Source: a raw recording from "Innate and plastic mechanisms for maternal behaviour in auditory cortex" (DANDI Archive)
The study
Virgin female mice can learn to retrieve isolated pups, which emit ultrasonic distress calls, while co-housed with a mother and litter. The authors imaged calcium in excitatory or inhibitory neurons of female auditory cortex during tones, recorded pup calls and tempo-morphed calls, to ask how much call sensitivity is innate and how pup experience and oxytocin shape it.

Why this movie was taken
The collection samples the same animals at baseline, around first retrieval and later. Here mouse NV37 (C57BL/6), a co-housed virgin tested for retrieval every 12 h, was imaged 24 h after first retrieving. Pup calls with altered inter-syllable intervals were played; sound times are not stored. The single grey panel is in vivo two-photon imaging of a calcium indicator (type not recorded) in excitatory neurons; a cell brightens as calcium rises with firing. The clip lasts 59.14 s (232 frames, about 0.26 s apart), cut from raw frames 879-1112 of 2020. It is a 3-frame running mean (0.8 s), lightly smoothed, with fixed contrast, gamma 0.7 and 1.5-fold enlargement. Motion and bleaching are uncorrected; scale is unknown; the picture may be rotated or mirrored.

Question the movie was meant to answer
Which excitatory neurons, if any, change in brightness during a session of tempo-morphed pup calls, and when? Without sound times, changes cannot be assigned to particular calls.

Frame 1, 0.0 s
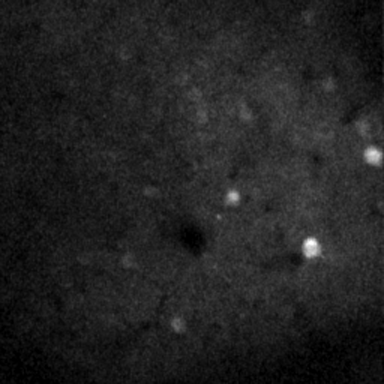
These are excitatory neurons in the auditory cortex of a virgin female that began retrieving pups a day earlier. Each responds when thalamic and cortical inputs drive it to spike; calcium then enters through voltage-gated channels and binds the indicator, which brightens quickly and fades over roughly a second as calcium is cleared. Local inhibition normally keeps such firing sparse, and work in this system suggests that pup experience and oxytocin shift the balance of excitation and inhibition, broadening the range of call tempos that cells accept. The morphed inter-syllable intervals probe that tuning.

At this moment most of the population appears quiet: a few somata stand out faintly above a diffuse haze, probably neuropil, the mesh of labelled dendrites and axons. Three cell bodies are much brighter, two of them strongly, and a fourth is modestly so. One frame cannot say whether they are firing or simply hold more indicator; their filled, rounded look, without a dark nucleus, would also fit heavy expression or chronically high calcium. Only a rise and fall would show activity. The unlabelled dark gap near the middle is probably a blood vessel, in cross-section or shadowing the tissue from above.

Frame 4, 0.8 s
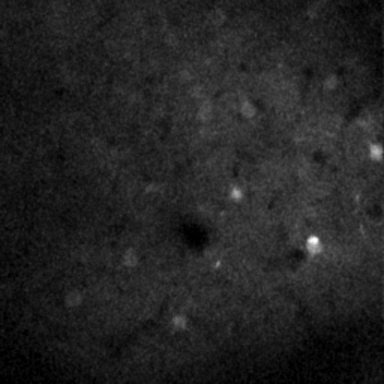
The tissue itself is shifting here, so no new firing can be claimed, but the three bright neurons are probably clearing calcium from spikes fired before the clip began. Within 0.8 s they lose about a quarter to two-fifths of their signal above the surrounding haze, while the modestly bright soma beyond the vessel gap loses only about 5%. A depth change should dim all of them, so calcium clearance explains the difference more simply, although sectioning nearer the cells' edges may add to it.

All the cell bodies and the presumed vessel gap slide together by about a quarter of a cell width, probably because the brain moved as the mouse shifted posture or breathed. The anatomy in view changes with them, so the plane probably now cuts a slightly different depth. Thin processes, perhaps dendrites or axons, appear near the edge-most bright cell, and a small bright punctum emerges beside the vessel gap as another fades. A faint soma becomes visible on the far side of the gap, and one in the upper group gains a clearer outline.

The brightest cell now shows an intense cap over a dimmer body; uneven indicator or an overlapping neighbour is likelier than local calcium entry.

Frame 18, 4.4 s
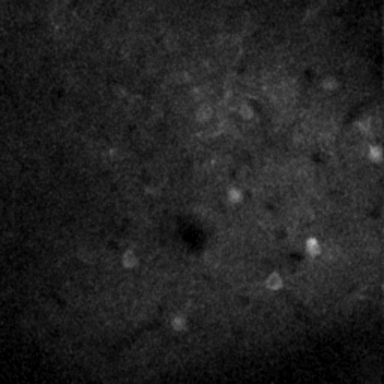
Two neurons have probably fired, the first convincing candidates for activity. The soma across the vessel gap brightens abruptly at about 3.6–3.8 s and has partly faded by 4.4 s, while a neuron below the brightest cell, previously lost in the haze, emerges at 3.8 s and is stronger at 4.4 s. Nearby bright somata stay nearly steady as this happens, which favours spike-driven calcium entry over movement, although a small depth change could still contribute. Both show a bright rim around a darker centre, as expected when the indicator fills the cytoplasm but stays out of the nucleus.

A punctum elsewhere appears by 2.0 s, peaks near 2.6 s and is half gone a second later; that quick rise and slower fall suggest an active dendrite, or a small cap of a soma, more than a process crossing the plane. Fine processes also brighten around the upper somata at the end, perhaps neuropil input.

The three bright cells keep dimming after the tissue has settled. Each has lost at least half of its starting signal by about 3.8 s, so they probably began the clip with high calcium from earlier firing; the brightest also shows a brief upturn near 3 s, perhaps a few added spikes.

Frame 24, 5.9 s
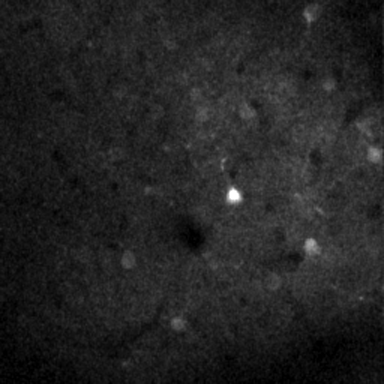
One neuron beside the vessel gap has fired strongly, probably a burst of spikes. It is among the somata that were bright from the start, so that one, at least, is not just a cell with static, heavy indicator. Its calcium climbs from about 4.6 s to a plateau by 5.1–5.4 s, and it stays very bright at 5.9 s; its core is clipped, so the true peak is hidden. The other bright somata barely change, which rules out a depth shift as the main cause. Sustained firing or slow calcium clearance could both hold it high.

The neuron below the previously brightest cell fades steadily into the haze, completing the rise and fall expected of a calcium transient. A soma at the field's upper edge brightens from about 5.4 s and is probably active too. Short processes also appear, one near the firing cell, perhaps its dendrite; but somata elsewhere lose their rims, so some depth drift continues. Cells are peaking one after another, not together.

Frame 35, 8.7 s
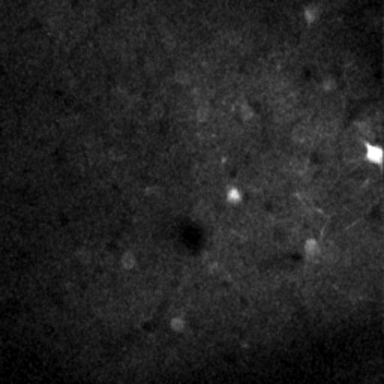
A second neuron has now fired strongly: the bright cell at the field's edge, steady until 7.7 s, reaches a clipped level by 8.2 s and holds it at 8.7 s. The fast rise suggests a burst of spikes, so this cell's earlier brightness was not just static indicator. Stubs of its dendrites light up with the soma, and fine straight processes appear nearby, some roughly in line with it. Back-propagating spikes probably carried calcium entry into its dendrites, though these processes could belong to other cells.

The neuron beside the vessel gap declines gradually over almost three seconds and remains bright. That is slower than the one-second clearance I suggested at the start; slow clearance or continued spiking could explain it.

Between these two somatic events, a long process lower down brightens by 6.4 s, peaks near 6.9 s and fades by 8.7 s. Neighbouring somata stay fairly steady, so it is probably an active dendrite whose soma lies out of plane, though a small depth shift remains possible.

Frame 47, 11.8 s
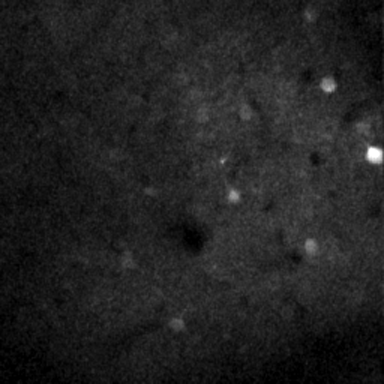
A third neuron has now fired: the soma in the upper group, between the bright edge cell and the field's upper edge, stays faint until 10.8 s, then brightens sharply by 11.3 s and holds at 11.8 s. Neighbouring somata stay nearly steady across that step, so spike-driven calcium entry explains it better than a depth change. It joins a sequence of cells active at different times, as expected of sparse firing, but whether a call drove it cannot be told.

The edge cell's soma stays clipped for more than three seconds, so any decline in its core is hidden. Its dendritic stubs thin and are nearly gone by 11.8 s. Thin dendrites have more membrane per volume and generally clear calcium faster than a soma, though slight depth drift could contribute. The fine straight processes had largely faded by 9.2 s, well before the stubs, which weakens my suggestion that they belong to this cell.

The neuron beside the vessel gap keeps dimming slowly, probably still clearing calcium.

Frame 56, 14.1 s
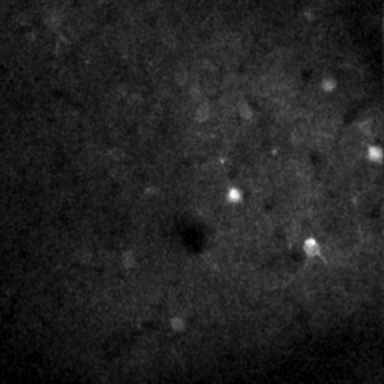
Two neurons fire here, about a second apart. The cell beside the vessel gap fires again: its calcium had almost stopped falling, then climbs from 12.8 s to a high level by 13.3–14.1 s. A fresh rise after some seven seconds of decline marks a second bout of spiking, so slow clearance alone cannot explain its signal.

Next, the soma below the edge cell, dim until 13.3 s, brightens sharply by 13.8 s and more by 14.1 s, while two or three thin dendrites fan out from its base. Back-propagating spikes probably raised calcium in them. Its cap is brightest, perhaps where cytoplasm is thickest around the nucleus.

A curved process nearby brightens from 12.3 s and is nearly gone by 14.1 s. Fading as that soma rises, it is probably another cell's dendrite, though slight depth drift could contribute.

The edge cell and the upper-group cell both dim, consistent with calcium clearance after their bursts. With some cells rising as others fall, a shared focus shift is unlikely.

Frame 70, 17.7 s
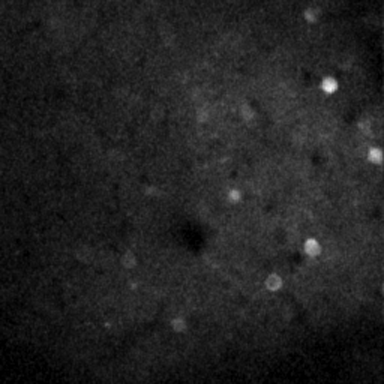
Four more bouts of firing fall in this interval, in two loose pairs. First, the upper-edge soma rises from 14.3 s, peaks near 15.1 s at a higher level than in its burst near 6 s, and then fades slowly. A small soma flanking the vessel gap, on the side away from the vessel-gap neuron and faint until now, brightens with it, peaks at 15.1–15.4 s and is largely gone within two seconds.

The second pair comes at the end. The upper-group cell, dimming after its 11 s burst, turns upward near 15–16 s, pauses, and then climbs strongly to a peak at 17.4–17.7 s, so its second bout probably came in two volleys of spikes. A soma beyond the neuron with the dendrite fan, lost in the haze until 16.4 s, emerges by 17.2 s and sharpens into a ring around a dark nucleus. It lies where a ring-shaped soma fired near 4 s, so it is probably the same neuron. Shared input, perhaps a call, could recruit each pair, but so could coincidence.

The neuron beside the vessel gap declines well within four seconds, apparently faster than before, so continued spiking probably prolonged its first decay, though clipping limits the comparison. The fan's dendrites fade by about 15.9 s while their soma stays bright. Fine processes near the edge cell peak at 15.9 s without any rise in that soma, again suggesting another cell's dendrite.

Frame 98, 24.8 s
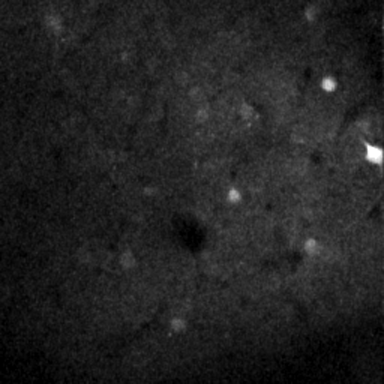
Four neurons that fired earlier fire again, one after another, so activity is concentrating in a few repeatedly active cells. The upper-group cell dims until about 20.6 s and climbs to its strongest peak so far near 22.0 s. The upper-edge soma follows, rising from about 21.8 s to a peak near 22.6 s, when the edge cell also makes a small step up. The neuron beside the vessel gap rises weakly at 19 s and more clearly by 23.6 s. The edge cell then jumps to a clipped level between 24.1 and 24.8 s, and its dendritic stubs return with its soma, which strengthens the case that they are its own and fill with calcium when it spikes. The staggered onsets do not suggest one shared trigger, although different call tempos could recruit different cells.

The ring-shaped neuron falls to half its peak in about 1.3 s and sinks into the haze by about 21 s, while the fan cell declines more slowly, over some seven seconds. The repeat firers lack dark nuclei. In other work, long indicator expression with nuclear filling went with slower, wider transients but also rarer and smaller ones (PMC9699699), so nuclear indicator might slow these cells' decay but would not by itself explain their frequent firing.

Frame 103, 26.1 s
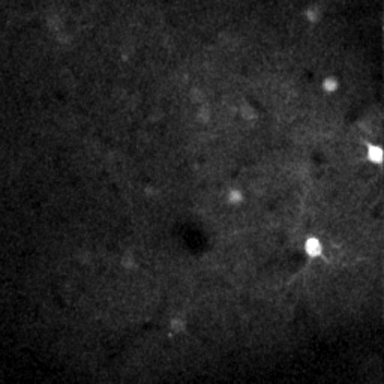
The neuron with the dendrite fan fires a second strong burst, joining the cells here that repeat. Its soma, still dim from its long decay, starts rising by 25.3 s and is clipped across about half of its body by 26.1 s. The bright edge cell stays clipped and the neuron beside the vessel gap and the upper-group cell hold or dim, so spike-driven calcium entry is the best explanation. The 0.8 s averaging stretches the onset, so the true rise is probably faster. The upper-edge soma adds a small rise at about 25.5 s, well below its earlier peaks.

The fan dendrites return with the soma, strengthening the case that they are its own and carry back-propagating spikes. Broken segments to one side brighten too, perhaps branches weaving through the imaging plane. A faint, blurred streak also grows on the side opposite the fan. It may be an apical dendrite slightly out of focus, which would suit a pyramidal cell with basal branches below, though other neuropil could produce it.

The cell follows the edge cell's onset by one to two seconds, so a shared trigger remains unproven.

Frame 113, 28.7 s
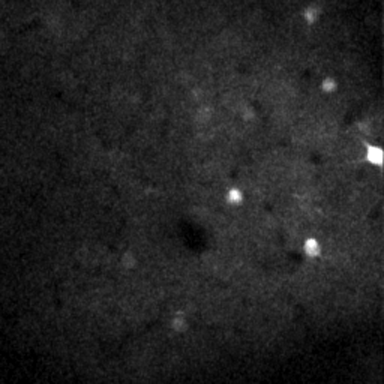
Two neurons fire again here. The upper-edge soma, still high from its earlier bouts, climbs from 27.4 s to one of its larger peaks at 28.2 s. The neuron beside the vessel gap is still fading at 26.6–26.9 s, turns upward around 27.4–27.9 s and is clipped at the core by 28.7 s, its fourth strong rise in this clip. The edge cell probably adds spikes at about the same time. Its clipped soma cannot report them, but its bright area widens by about half from 27.6 to 28.4 s and its dendritic stubs strengthen. Shared input could drive all three, though slightly different onsets do not require it.

The fan cell is clearing calcium. Its basal dendrites and the streak opposite them are nearly gone by 27.4–27.9 s, while the soma dims slowly, as after its first burst.

Between these cells, two short segments and a thin curved process brighten together around 26.9–27.4 s and fade after 28.2 s. The same two segments lit near 6 and 8 s, when no soma beside them rose clearly, so they are probably dendrites of one neuron lying out of the plane. They rise after the fan cell's streak rather than with it, so they say little about whether that streak is its apical dendrite.

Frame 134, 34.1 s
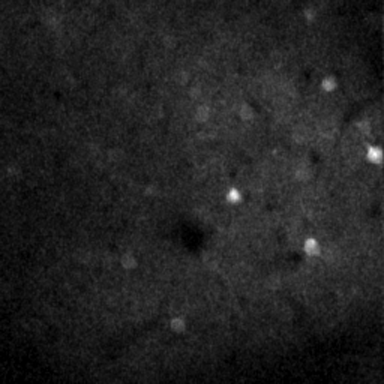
The neuron beside the vessel gap completes the burst that began near 28 s: its clipped area is largest around 29.2–30.2 s, then contracts through 34.1 s, with a slight pause near 33 s. The edge cell loses its stubs first; its soma is only partly clipped by 34.1 s, finally revealing a decline. With the fan cell also dimming, most repeat firers are clearing calcium. The exception is the upper-group cell, which rises by about half from 30.7 to 31.7 s and then fades, a modest further bout. No strong burst starts after 30 s.

Between the edge cell and the vessel-gap cell, another neuron probably fires briefly. A small soma emerges at 29.4–29.7 s with a thin dendrite running obliquely from it; the dendrite is nearly gone by 30.5 s, while the soma halves in just over a second and sinks toward the haze over the next few seconds. That order fits spike-driven calcium clearing faster from thin processes. The segments seen just below it until 28.2 s stay dark as it fires, so they probably belong to a different neuron.

The punctum near the vessel gap that showed at 0.8 s flashes again near 30 s, with a quick rise and slower fall while neighbouring somata stay put, so it is probably active too.

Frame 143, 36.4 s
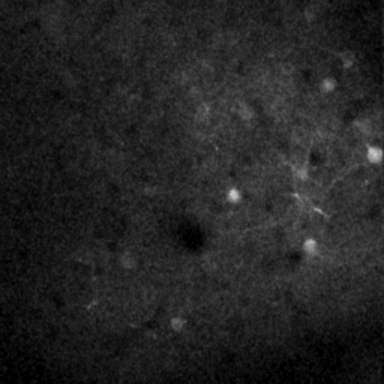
Two neighbouring neurons probably fire nearly together between the edge cell and the vessel-gap cell. The small soma there, sunk in the haze until about 35.3 s, strengthens through 36.4 s as branches appear from it, its second bout. Just below it, the two bright segments light up from 35.6 s, along with the long curved process that reaches toward the edge cell. Those segments and that process also lit together near 27 s without this soma, and the segments stayed dark when it fired near 30 s, so they are probably another neuron's dendrites rather than its own. Overlapping branches make the division between the two uncertain. The edge cell's soma keeps dimming, so the curved process is not reporting its firing.

A soma beyond the upper-group cell emerges with a thin process by 36.4 s and is probably firing too. Fine processes appear even across the vessel gap while the upper-edge soma fades, so a small depth shift may add to this picture; widespread input is the alternative.

The fan cell interrupts its decline with a small rise near 34.6 s, probably a few spikes. The vessel-gap and upper-group cells go on clearing calcium overall, and the edge cell loses its clipping.

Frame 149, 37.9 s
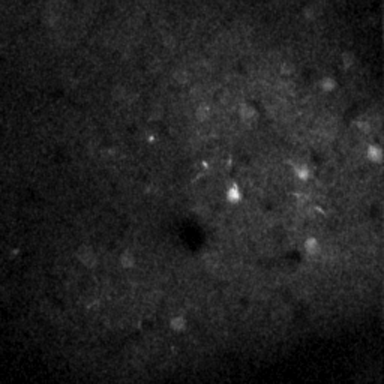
The small neuron between the edge cell and the vessel-gap cell did fire, and its calcium now clears in the order expected after a burst. Its soma climbs from 36.4 s to a peak at 37.6 s, while the branches attached to it peak near 36.9–37.1 s and shrink to stubs by 37.9 s. The soma staying bright as the dendrites fade favours back-propagating spikes and faster dendritic clearance over a depth shift alone. The segments below it and the long processes fade over the same second, probably from another neuron that fired with it.

The neuron beside the vessel gap then begins a fifth strong rise: it is still losing calcium at 37.4 s and gains more than half again by 37.9 s. A short process above it and nearby segments and puncta brighten from about 36.6–37.1 s, before the soma does. Spikes starting in this cell should raise the soma's calcium just as early, so these pieces may belong to other cells, or report dendritic input that preceded its spikes.

The soma beyond the upper-group cell fades with its thin process, consistent with a brief transient. Another soma, in the upper group, appears at 36.6 s and is gone by about 37.9 s; so short and symmetrical a flash could be weak firing or a brief depth shift. The edge and fan cells dim slightly.

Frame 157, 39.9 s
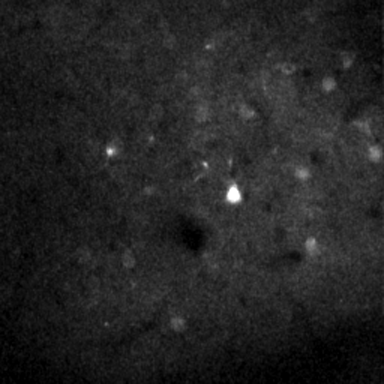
The neuron beside the vessel gap carries its fifth strong rise to a peak: its soma goes from partly clipped at 38.1 s to almost wholly clipped by 38.7 s and stays there through 39.9 s, so its peak is hidden. The soma tapers toward a short process above it, as a pyramidal cell narrowing into its apical dendrite would. A neighbouring segment falls by about half between 37.9 and 38.9–39.2 s, then returns fully by 39.7 s. A second volley of spikes could refill fast-clearing dendrites, but the segment lit before the soma did, so it is not secure as this cell's branch, and a small depth shift remains possible.

Well away from it, the site of the punctum that flashed near 2.6 s lights again, now more strongly, as a bright spot by 39.7 s with a dimmer rounded body beside it by 39.9 s. Two flashes of one small body, with other cells unchanged, suggest a neuron just touching the plane that fires occasionally. The soma beyond the upper-group cell also rises a second time, peaking near 39.7–39.9 s. Faint rings near it sharpen simultaneously, which could be activity or drift.

The small neuron keeps clearing calcium, the processes around it nearly gone by 39.2 s.

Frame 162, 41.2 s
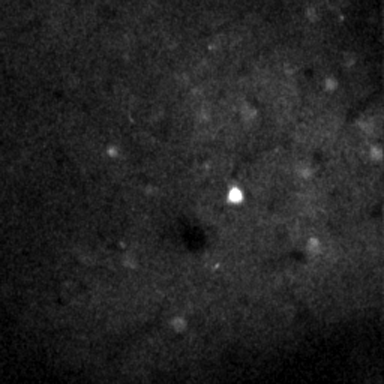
The neuron beside the vessel gap is holding very high calcium after its fifth strong rise, while the fine processes around it go dark. Its soma stays clipped, but its taper shortens between 40.2 and 40.7 s, leaving a rounder body. The process above fades over the same time, and the neighbouring segments are nearly gone by 41.2 s. Fast dendritic clearance after a burst fits this, and so does a small depth shift.

Some movement is likely: the somata slide together by about a tenth of a cell width or less, and the faint rings toward the field's upper edge blur. Not everything that appears is drift, however. The punctum just beyond the vessel gap that flashed near 1 and 30 s returns from 40.5 s, and the upper-edge soma starts a weak rise at 41.0–41.2 s, each more easily explained by activity. A spot beside that soma appears too and could be either.

The bright spot at the site of the early punctum peaks near 40.2 s and dims into a small rounded body, falling by half in little over a second, so it was a brief transient, as at its first flash. The small neuron between the edge and vessel-gap cells dims further, still clearing calcium.

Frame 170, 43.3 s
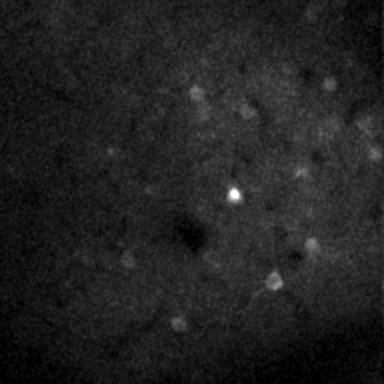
The ring-shaped neuron near the fan cell, on the side away from the edge cell, fires again. Its soma is lost in the haze until 41.7 s, shows as a faint ring at 42.0 s, and strengthens through 43.0–43.3 s to its highest level yet. It occupies the site of the ring-shaped somata that fired near 4 and 17 s, so this is probably its third bout. Neighbouring somata stay nearly steady, so calcium entry from spiking explains this better than a depth shift. A thin dendrite brightens from its base by 42.5–43.0 s, probably carrying back-propagating spikes. The angular soma, dark nucleus and tapered top suit a healthy pyramidal cell.

The small neuron between the edge and vessel-gap cells fires a third time almost in step with it: its signal nearly doubles from 41.5 to 42.5 s, with short stubs, then falls again within a second. Another soma, beyond the vessel-gap cell toward the field's upper edge, edges up from 42.5 s and is clear by 43.3 s, probably starting to fire.

The upper-edge soma peaks weakly near 41.5 s and fades. The vessel-gap neuron's clipped core shrinks steadily as its calcium clears.

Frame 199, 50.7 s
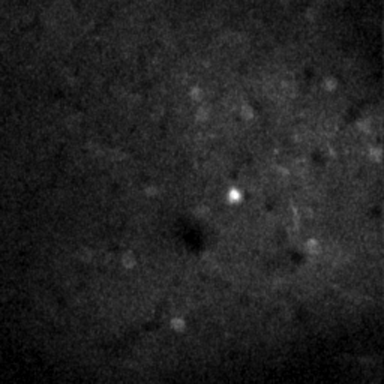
The soma beyond the vessel-gap cell, toward the field's upper edge, confirms its firing with one of the stronger bursts here: its calcium jumps to a peak near 44.0 s, with short processes around it, falls by half in about two seconds and is a faint body by 50.7 s. Nearby somata stay steady, so spiking explains this better than a depth shift.

The vessel-gap neuron fires a sixth strong burst. Its calcium falls until 46.6 s, then is clipped again by 47.1 s, when the soma regains its tapered top, and it clears slowly to 50.4 s. Weaker firing accompanies it. The upper-edge soma rises to a small peak near 46.3 s, and the ring-shaped neuron shows a slight second rise by 46.9 s. A small body beside the edge cell flashes from 47.1 to 47.6 s with a short process, then fades. The soma flanking the vessel gap brightens briefly at 49.2 s, its second bout. The edge and fan cells show no new burst, so the set of active cells has changed rather than shrunk.

The ring-shaped neuron loses its dendrite by 44.5 s, while its soma takes until about 49–50 s to sink into the haze, again fitting faster dendritic clearance.

A long process beyond it lights at 44.5–45.8 s, where one lit near 7 s; its abrupt rise, without a rise in the neighbouring soma, suggests an out-of-plane cell's dendrite. Another appears beside the fan cell at 50.4–50.7 s.

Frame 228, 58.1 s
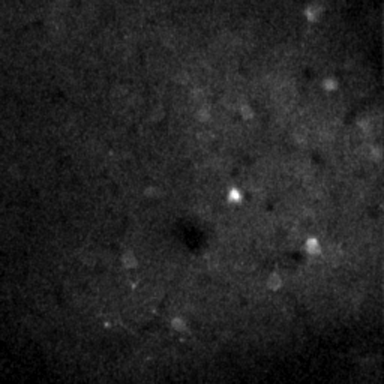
The fan cell fires a third strong burst after nearly thirty seconds without one. Its soma starts rising by 54.3 s, is brightest near 55.0 s, then dims through 58.1 s as calcium clears. A thin dendrite at its base and a branch beside it appear during the burst and are nearly gone by 58.1 s, probably carrying back-propagating spikes. A faint streak on the opposite side also returns at the burst, as it did near 26 s, which strengthens the case that it is this cell's apical dendrite. A long process beyond it lights at 53.0–54.3 s and is nearly gone by the somatic peak. The same process lit near 7 and 45 s, so it is probably the dendrite of another cell that fires out of the plane.

The vessel-gap neuron rises modestly at 51 s, decays to a low near 56.1 s, then climbs in its seventh strong rise to 57.6 s. The upper-group cell brightens modestly at 52.0 s and again at 56.8 s, probably from weaker spiking. A spot well away from these cells flashes near 54 s.

From about 57.3 s the ring-shaped neuron and the upper-edge soma reappear, probably firing again, while puncta and fine processes light beyond the vessel gap. Shared input could explain this coincidence, and so could chance; a slight tissue slide of under a tenth of a cell occurs here too.

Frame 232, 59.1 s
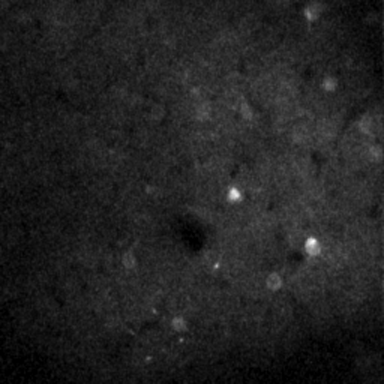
Fine processes beyond the vessel gap probably become active in turn during this last second. Two puncta that peaked together at 58.1 s fade by half within about a second, while three others around the soma below rise together from 58.1 s to a joint peak at 58.6–58.9 s. The tissue barely slides and faint somata and vessels look the same, so a change of depth is a weak explanation. Puncta that rise as a set may be branches of one neuron crossing the plane. The punctum beside the gap that flashed near 1, 30 and 41 s appears again at 58.9–59.1 s.

The fan cell turns from decay to a rise of nearly a third, its cap brightening from 58.6 s, probably a few added spikes. The ring-shaped neuron dips and rises again, losing its tapered top and becoming rounder, and the upper-edge soma holds its level. The upper-group cell dims and the vessel-gap neuron declines, consistent with calcium clearance.

Across the minute, firing was staggered and dominated by a few repeatedly active neurons; without sound times, none can be called call-responsive.

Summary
Excitatory auditory cortical neurons spike when thalamic and cortical input overcomes local inhibition; calcium then enters and brightens the indicator. Here a few neurons fired repeatedly and mostly in turn while most others stayed faint.

- The vessel-gap neuron rose strongly or clearly seven times, near 5, 13, 24, 28, 38, 47 and 57 s, with weaker rises near 19 and 51 s.
- The edge cell fired strongly near 8 and 24 s, perhaps again at 28 s, then declined until nearly lost.
- The upper-group cell fired near 11, 17 and 22 s, then weakly near 31, 52 and 57 s.
- The fan cell fired near 14, 26 and 55 s. The fan, edge and vessel-gap cells all started bright and had lost at least half of that signal by about 4 s, so they were probably clearing calcium from earlier bursts.
- The soma toward the upper edge fired once, strongly, at 44 s.
- The upper-edge soma fired moderately near 6, 15, 22 and 28 s, and weakly or moderately near 41, 46 and 58 s.
- Smaller transients came from the ring-shaped neuron (4, 17 and 43 s, probably 57 s), the small neuron (30, 37 and 42 s) and the soma flanking the vessel gap (15 and 49 s).

Several somata brightened with dendrites, probably carrying back-propagating spikes. Tissue movement was clear only at the start and slight later.

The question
The movie answers this partly. It shows clearly that at least six excitatory neurons change in brightness, and when: the edge cell is clipped at 11.8 and 28.7 s but faint at 59.1 s; the upper-group cell is bright at 11.8 s; the vessel-gap neuron peaks near 39–41 s; the fan cell is dim at 11.8 and 50.7 s but bright at 28.7 and 59.1 s; the soma toward the upper edge appears only around 44 s; the upper-edge soma rises and falls several times. Steady neighbours argue against movement for these. The ring-shaped, small and flanking neurons are nearly as secure, since each rises and decays more than once. Faint rings and some puncta remain ambiguous. Onsets in ten cells were no more aligned with one another than when each trace was shifted at random, so no shared trigger shows, though a minute of data could hide a weak one. Without sound times, call responses, tempo preference and any effect of retrieval experience cannot be judged.

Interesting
1. The vessel-gap neuron's strong rises mostly come 8–10 s apart, with one gap nearer 5 s, but its weaker rises at 19 and 51 s break the pattern. In another clip of what appears to be the same field, from the same mouse at the same 24 h stage, it rose strongly near 14 and 50 s and weakly near 24 s. Stimulus schedule, a slow brain state or chance could explain the spacing; confidence in a rhythm is low. Analyse all 2020 frames against the sound log and compare with silence.

2. The repeat firers mostly look filled, while the ring-shaped neuron keeps a dark nucleus. The ring's signal halves in about 1.3–1.5 s, against 2–4 s after strong bursts in the upper-group, fan and upper-edge cells. Nuclear indicator could slow decay, and in other work long expression with nuclear filling went with slower but rarer transients (PMC9699699), so it would not explain frequent firing. Larger bursts would also slow decay. Confidence is moderate for the difference, low for the cause. Compare decay times with a nucleus-excluded indicator, or record spikes directly during imaging.

3. Dendrites of the edge, fan and small neurons fade before their somata, which fits faster clearance in thin processes. Other processes light repeatedly without a visible soma: two segments near the small neuron (6, 8, 27 and 37 s), a long process beyond the ring-shaped neuron (7, 45 and 54 s) and a punctum by the gap (1, 30, 41 and 59 s). They probably belong to neurons out of the plane, or report local dendritic events. Confidence is moderate for the order and for activity, low for local events. Fast volumetric imaging of sparsely labelled cells would separate these.

